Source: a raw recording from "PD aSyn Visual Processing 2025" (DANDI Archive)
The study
The collection concerns visual processing in mice in relation to alpha-synuclein, the protein that aggregates in Parkinson's disease. Primary visual cortex (V1) was imaged by two-photon microscopy. The files do not say which mice were disease models and which were controls.

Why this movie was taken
It is one of many V1 recordings, not chosen for what it shows. The mouse (male) was probably viewing drifting gratings (session label 'DG'), but no stimulus times are stored. Treatment is not stated. The same recording is filed under two mice (312, 2mpi; 627, 5mpi; mpi probably means months post-injection), so animal and time point are uncertain. The marker is jRGECO1a, a red calcium indicator that brightens when neurons fire, shown in grey. Left: fluorescence at fixed contrast. Right: change from baseline (dF/F against each pixel's 25th percentile in this clip), black -7.2%, white +39.8%; its fine grain is noise, and tissue movement can make small specks flicker. Raw rate 10 Hz; 4 raw frames averaged per frame, so 0.4 s apart, 0 to 59.6 s, an excerpt (raw frames 388-987 of 1500). Rigid motion correction and smoothing were applied; bleaching was not corrected. Scale is not recorded; the view may be rotated or mirrored.

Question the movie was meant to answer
Does calcium signal change in this V1 field during the clip, and if so where, when and for how long?

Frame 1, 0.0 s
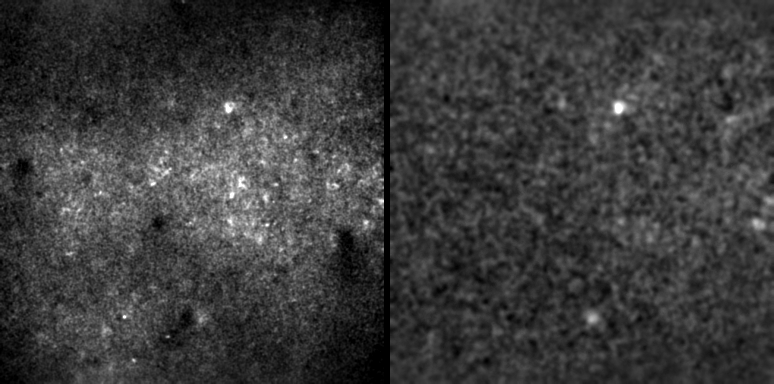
This is a patch of mouse primary visual cortex, where neurons lie in a felt of dendrites, axons and synapses (the neuropil) threaded by blood vessels. When a V1 neuron fires, voltage-gated channels let calcium in; jRGECO1a binds it and brightens, then fades over roughly a second as pumps and buffers clear the calcium. In other mouse V1 recordings, drifting gratings drive subsets of neurons tuned to orientation and direction, while arousal and locomotion can lift many cells and the neuropil together. The clip asks which of these patterns appears here; with no stimulus times, and mouse and disease status uncertain, it cannot by itself tie activity to a grating or to alpha-synuclein.

Right now the network is mostly quiet, with sparse activity. One compact, probably somatic source above the brightest neuropil reaches the top of the dF/F scale, so its calcium is well above its own baseline, probably after a recent burst of spikes. A weaker source lies beside a dark gap in the lower tissue, and another near the lateral edge of the field. The dark gaps are probably vessels, which lack indicator. Many small bright specks in the raw fluorescence show little dF/F, so they are bright at rest, perhaps from high expression or indicator accumulation, rather than firing now.

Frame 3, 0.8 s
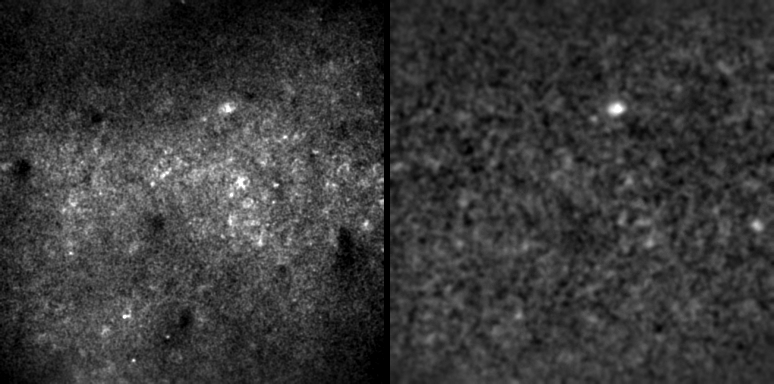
Activity stays sparse, with each active cell following its own time course rather than the field rising together. The strong, probably somatic source above the brightest neuropil holds near the top of the dF/F scale throughout. Calcium is therefore probably still entering about as fast as pumps and buffers remove it, as in continued spiking, although clipping at the top of the scale could hide a slow decline.

The source beside the lower dark gap behaves differently: it dims by 0.4 s and merges with the background by 0.8 s. That fits the tail of a transient begun before the clip, as calcium is cleared and leaves jRGECO1a. The edge source brightens at 0.4 s, then falls back partway. A few faint spots appear only at 0.4 s, too briefly to count as firing. A bright speck in the lower tissue smears into a pair by 0.8 s, so slight tissue movement may contribute to these changes.

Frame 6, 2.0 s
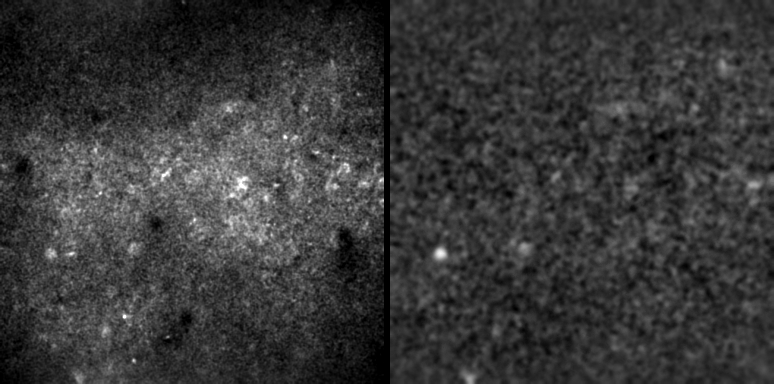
Activity passes from one small set of neurons to another, while the population as a whole stays quiet. The strong source above the brightest neuropil stops being driven: its dF/F falls sharply by 1.2 s and reaches background by 1.6 s, as does the source near the lateral edge. This fits spiking that ended around 0.8 s, with pumps and buffers then clearing the calcium, though a small focal shift could steepen the drop.

Meanwhile, cells in the lower tissue switch on at different moments. One flares at 1.2 s and is fading by 1.6 s; another peaks at 1.6 s and dims by 2.0 s; a third, near the side of the field, is faint until it brightens strongly at 2.0 s. Several look like rounded bodies in the raw fluorescence, so they are probably somata. A source at the bottom edge stays raised from 1.2 s. Such staggered timing argues against a shared arousal surge or whole-field movement, but cannot show whether a grating drove any of them.

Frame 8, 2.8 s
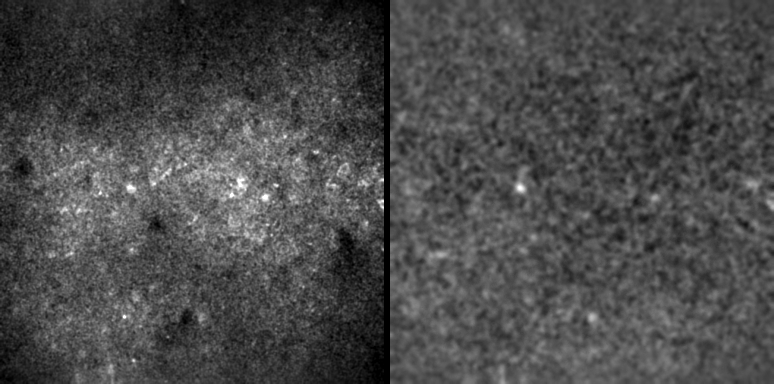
The sparse hand-over continues, with different cells active at almost every step. A source near the lateral edge, only faint at 2.0 s, reaches the top of the dF/F scale at 2.4 s and is faint again by 2.8 s, consistent with a short burst of spikes. The cell at the opposite side fades more gradually, dimming at 2.4 s and leaving only a weak streak at 2.8 s, as expected if spiking stopped and calcium is being cleared. By then a new compact source has brightened in the mid-tissue, and a weaker one reappears beside the lower dark gap, probably the cell seen at 0.0 s firing again.

The diffuse signal meanwhile climbs across the whole field, from about 1% above baseline at 1.6 s to 7% at 2.8 s, most in the lower tissue. Neuropil could do this, as dendrites and axons of many cells take up calcium together; in other V1 recordings, gratings drive neuropil more reliably than single somata (PMC5519560). A focal shift is unlikely, because the constantly bright specks and the dark gaps keep their contrast. Stray light, for example from a stimulus screen, remains possible.

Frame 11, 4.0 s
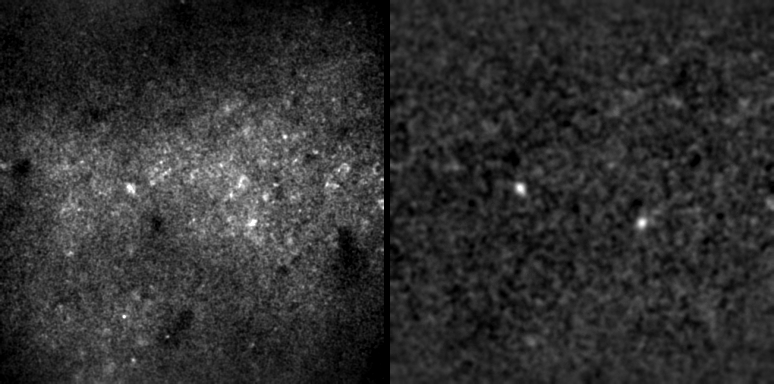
One neuron now dominates while the rest of the population quiets. The compact mid-tissue source that appeared at 2.8 s strengthens through 3.2 s to its largest at 3.6 s, then shrinks by 4.0 s, though its core stays near the top of the dF/F scale. Calcium probably built up over repeated spikes before clearance began to win. At 4.0 s a second source, just below the brightest neuropil, jumps from background to near the top of the scale, as expected if a separate cell has just fired a burst.

The diffuse lift seen at 2.8 s drains away by 4.0 s across the whole field, from 7% to near baseline, roughly halving every 0.4 s. That matches jRGECO1a elsewhere in V1, where the signal halves about 0.4 s after a stimulus ends (PMC4846379), so falling neuropil calcium can explain it. The constantly bright specks do not change with it, which argues against a focal shift. The source beside the lower gap is gone by 3.2 s, as a very short event would be.

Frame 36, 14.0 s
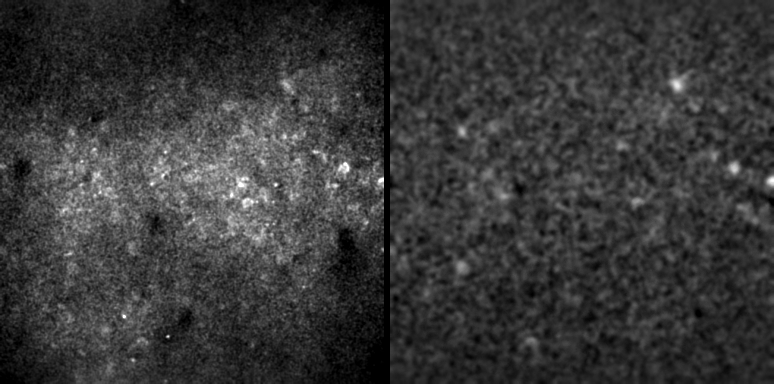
V1 shows its first strong joint activation, then returns to sparse firing. From 6.0 to 7.2 s about ten to fourteen cells are active together, increasingly in the lower tissue, while the diffuse signal peaks about 10% above baseline at 6.4 s. By 8.4 s no cell stands out and the background is below baseline. Cells and neuropil rising together suggest shared synaptic drive, although the constantly bright specks soften slightly at 6.8 s, so the tissue probably moved a little. A second lift at 10.8 s, the largest yet at 11%, comes without softening. With the one at 2.8 s, these lifts are spaced about 4 s apart.

The mid-tissue cell joins both, firing from 6.4 to 8.0 s and 10.8 to 12.0 s and staying quiet between. A ring-shaped cell near the lateral edge, probably a soma with indicator excluded from its nucleus, keeps different times, peaking at 10.0, 12.0 and 14.0 s. Its neighbour, bright at 11.6 to 12.0 s, does not share the other peaks, so local input is not driving them as a unit. In the lower tissue, one cell fires at 6.0 to 6.8, 9.2 and 12.8 s, and a source at the upper margin of the bright neuropil rises by 14.0 s.

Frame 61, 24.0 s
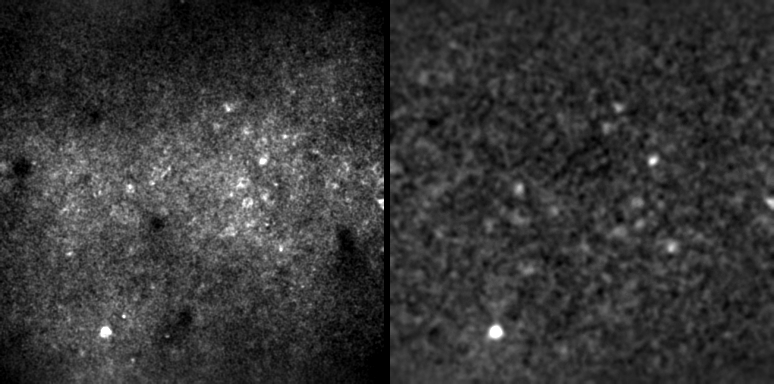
V1 alternates between two patterns of activity, with a near-silent moment between. Diffuse lifts recur at 14.8, 18.4 to 18.8 and 22.8 s, keeping the 4 s spacing, and the mid-tissue cell fires with or just after each: 14.8 to 15.6, 18.8 to 19.6 and 23.2 to 24.0 s, plus once out of step at 20.8 s. Between lifts, at 16.8 s, the neuropil brightens mainly toward the upper tissue, with a thin branching streak that is probably active dendrite or axon, and other cells fire. Inputs of different timing therefore seem to reach different parts of the field. A repeating stimulus could do this, but its timing is not recorded.

At 20.0 to 20.4 s hardly any source stands out and the background is at its lowest in this stretch. The ring-shaped cell near the lateral edge fires again at 22.0 to 22.4 s, with a strong cell in the upper tissue. The diffuse signal peaks at 22.8 s, about 10% above baseline, and is already falling when the mid-tissue cell reaches the top of the scale at 23.2 to 23.6 s. A rounded cell in the lower tissue, probably a soma, jumps from background to saturation at 24.0 s, after the lift has passed.

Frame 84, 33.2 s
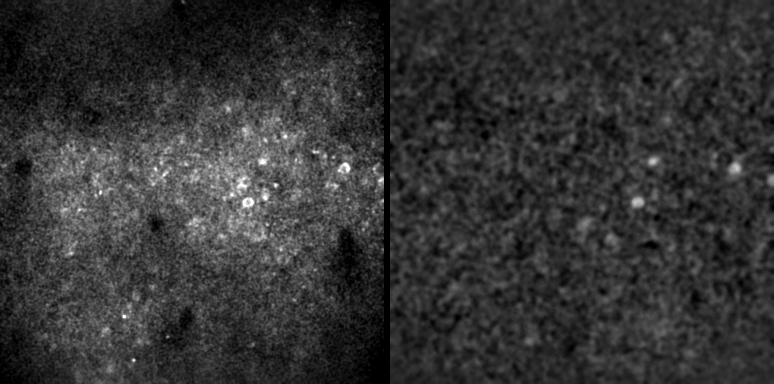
The diffuse lifts keep returning every 4 s, at 26.8 and 30.8 s, while individual cells follow their own courses. The lower-tissue cell that saturated at 24.0 s stays near the top of the scale until 25.2 s, about 1.2 s, then clears by 26.0 s, as expected if a sustained burst ended. The mid-tissue cell joins the 26.8 s lift only weakly, fires strongly at 28.8 s and is hardly active at 30.8 s, so it is not bound to every cycle.

The lift at 30.8 s, 9% and strongest in the lower tissue, comes with few bright cells. The background then falls to 4% below baseline at 32.0 to 32.4 s, about as low as at 8.4 s. The constantly bright specks hold their brightness through both, so a shift in depth, or blood absorbing more light, is unlikely. Something diffuse was added and then removed: neuropil calcium, stray light, or both. The dip also appears in the dark gaps, so it need not mean that neurons were silenced.

By 33.2 s the background has recovered and a few ring-shaped, probably somatic, cells are active in and beside the brightest neuropil. One, also active at 29.6 s, strengthens from 32.8 s; the cell near the lateral edge brightens again after 30.4 s.

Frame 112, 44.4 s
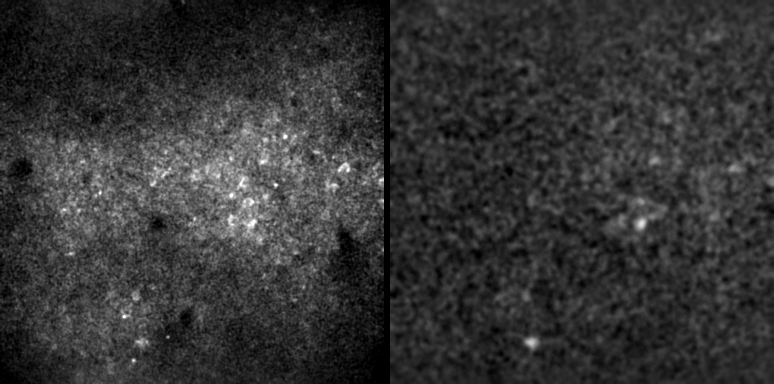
V1 repeats a joint activation, then quiets. Around the lift at 34.8 s, at 35.6 s, the mid-tissue cell and two rounded cells in line below it are near or at the top of the scale together, as they were at 6.8 s. The mid-tissue cell stays high until 36.8 s and the other two until 37.2 to 37.6 s. The same three cells recurring together suggests a shared input. The constantly bright specks soften at 35.6 to 36.4 s, so slight movement, perhaps of the animal, accompanies this. Motion may exaggerate the signal; in other V1 work, locomotion also enlarges visual responses (PMC5030095).

Further lifts at 38.8 and 42.8 s keep the 4 s spacing, each followed by a dip below baseline, at 40.0 and 44.0 s. The mid-tissue cell saturates at 38.8 to 39.6 s and fires again at 42.8 s, with another cell below it. The ring-shaped cell near the lateral edge fires between the lifts, strongest at 34.0 s and again from 40.4 to 42.4 s, as does a lower-tissue cell at 33.6 to 34.4 and 40.4 to 40.8 s. Different cells thus favour different halves of the cycle.

At 44.4 s a source below the brightest neuropil brightens within an irregular halo, perhaps a cell firing among active neighbours.

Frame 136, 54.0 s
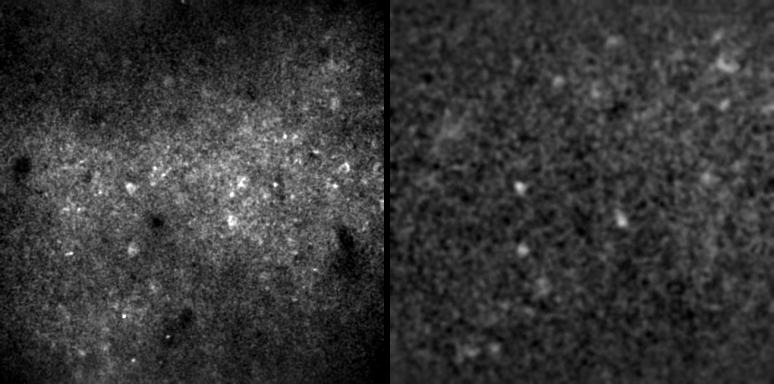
V1 becomes more active than at 44.4 s, and the mid-tissue cell gives its longest strong signal so far. The halo source resolves at 44.8 s into a saturated cell with active neighbours. The mid-tissue cell then fires with the lift at 46.8 s, starts again at 50.0 s, just before the lift at 50.8 s, and stays at or near the top of the scale until 52.0 s. Calcium probably keeps entering through repeated spiking, although saturation hides separate bursts. The signal falls by 52.4 s, is faint at 52.8 s, returns strongly at 53.2 to 53.6 s and dims by 54.0 s.

The lift at 50.8 s is strongest in the lower tissue. At 51.2 to 52.0 s the two cells in line below the mid-tissue cell join it, the grouping seen at 35.6 s, with other lower-tissue cells. A largely different set, including cells in the bright neuropil, stands out at 52.4 to 52.8 s. By 53.6 s that set has faded, leaving the mid-tissue cell and a cell below the brightest neuropil last bright at 50.4 s. Neuronal groups taking turns would explain this. The constantly bright specks soften at 51.6 s, so slight movement contributes there, but they are not lost during the pauses, which argues against the focal plane leaving and returning.

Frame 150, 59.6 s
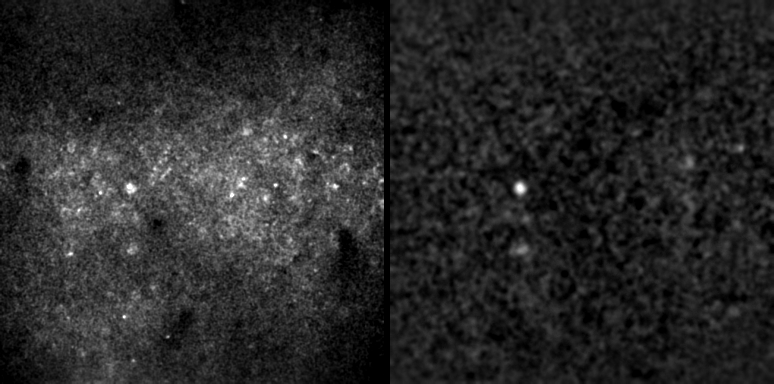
V1 completes two more cycles, with its clearest co-activation of this stretch between them. The mid-tissue cell fires with the lift at 54.8 s, peaking at 55.2 s, and again with the lift at 58.8 s, when it is already near the top of the scale. It stays there to 59.6 s while the background falls below baseline, so its signal is local and not part of the diffuse change.

Other cells act between the lifts. At 55.6 s a source at the upper side of the bright neuropil and the ring-shaped cell near the lateral edge are strong; only the ring cell clearly outlasts the next step. At 56.8 s a cluster in the upper tissue and several lower-tissue cells are bright together, so shared synaptic input is plausible. The cluster fades over about a second, as expected from calcium clearance, while most lower cells fade by 57.2 s. At 58.0 s almost nothing stands out, yet part of the cluster and the ring cell return faintly at 58.4 s. The constantly bright specks stay steady, so a weak second drive is likelier than a focal change.

Overall, calcium changes as brief, local, recurring transients set on a diffuse cycle of about 4 s. The spacing suggests a repeating stimulus, but no stimulus record confirms it.

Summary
V1 neurons fire, calcium enters through voltage-gated channels, and jRGECO1a brightens until pumps and buffers clear it. Two kinds of change overlap. Small sets of cells give brief local transients in turn. Beneath them the diffuse signal lifts across the whole field every 4.0 s, fifteen times from 2.8 to 58.8 s, by about 6 to 11% above baseline, then falls within about a second. The lift is largest in part of the lower tissue, where it also outlasts the rest by about 0.4 s. One mid-tissue cell fires with or just after nearly every lift, weakly at 26.8 s and hardly at all at 30.8 s, and stays saturated from 50 to 52 s. About twelve active sources favour the time of the lift, while about seven, including the ring-shaped cell near the lateral edge, favour the opposite half of the cycle. Many cells act together at 6.0 to 7.2, 35.6, 51.2 to 53.2 and 56.8 s; almost none do at 8.4, 20.0 to 20.4, 32.0 and 38.0 s. Small constantly bright specks keep their contrast through the lifts and dips, so focal shift does not explain the cycle; slight movement is detectable only at about 6.8, 35.6 to 36.4 and 51.6 s.

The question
Largely answered. Calcium signal clearly changes: local transients occur throughout the field, above the brightest neuropil (0.0 s), in mid-tissue (from 2.8 s), near the edge and in the upper and lower tissue. Most last about 0.4 to 2 s, the longest just over 2 s. The diffuse signal changes everywhere, each lift lasting about 1.2 s every 4 s. Its larger, slower part in the lower tissue is probably neuropil calcium. A weaker part also appears in the dark gaps and the dim upper tissue, where stray screen light or out-of-focus fluorescence could produce it. Spike counts, responses to particular gratings and any alpha-synuclein effect cannot be determined.

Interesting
1. The 4 s cycle, with cells preferring opposite halves of it, fits a repeating visual stimulus with two alternating epochs. Another recording of this dataset labelled for gratings shows nearly the same period (3.96 s, indistinguishable here); one with an uncertain stimulus label shows it only weakly. High confidence in the spacing, moderate in a stimulus cause. Test with stimulus timestamps, blank-screen recordings and a laser-off recording to measure stray light.

2. The mid-tissue cell and two cells in line below it are strongly active together at about 6.8, 35.6 and 51.6 s, the moments with slight tissue movement. Running or arousal could recruit them; locomotion enlarges visual responses in other V1 work (PMC5030095). Low to moderate confidence, because motion can also distort the signal. Test with running and pupil records and a calcium-insensitive second fluorophore.

3. Small specks stay bright in raw fluorescence with little dF/F. They may be indicator accumulated in lysosomes, known for jRGECO1a in mouse V1 (PMC4846379), or autofluorescent deposits. Low to moderate confidence. Test with LAMP1 staining, alpha-synuclein staining and spectral imaging of tissue without indicator.

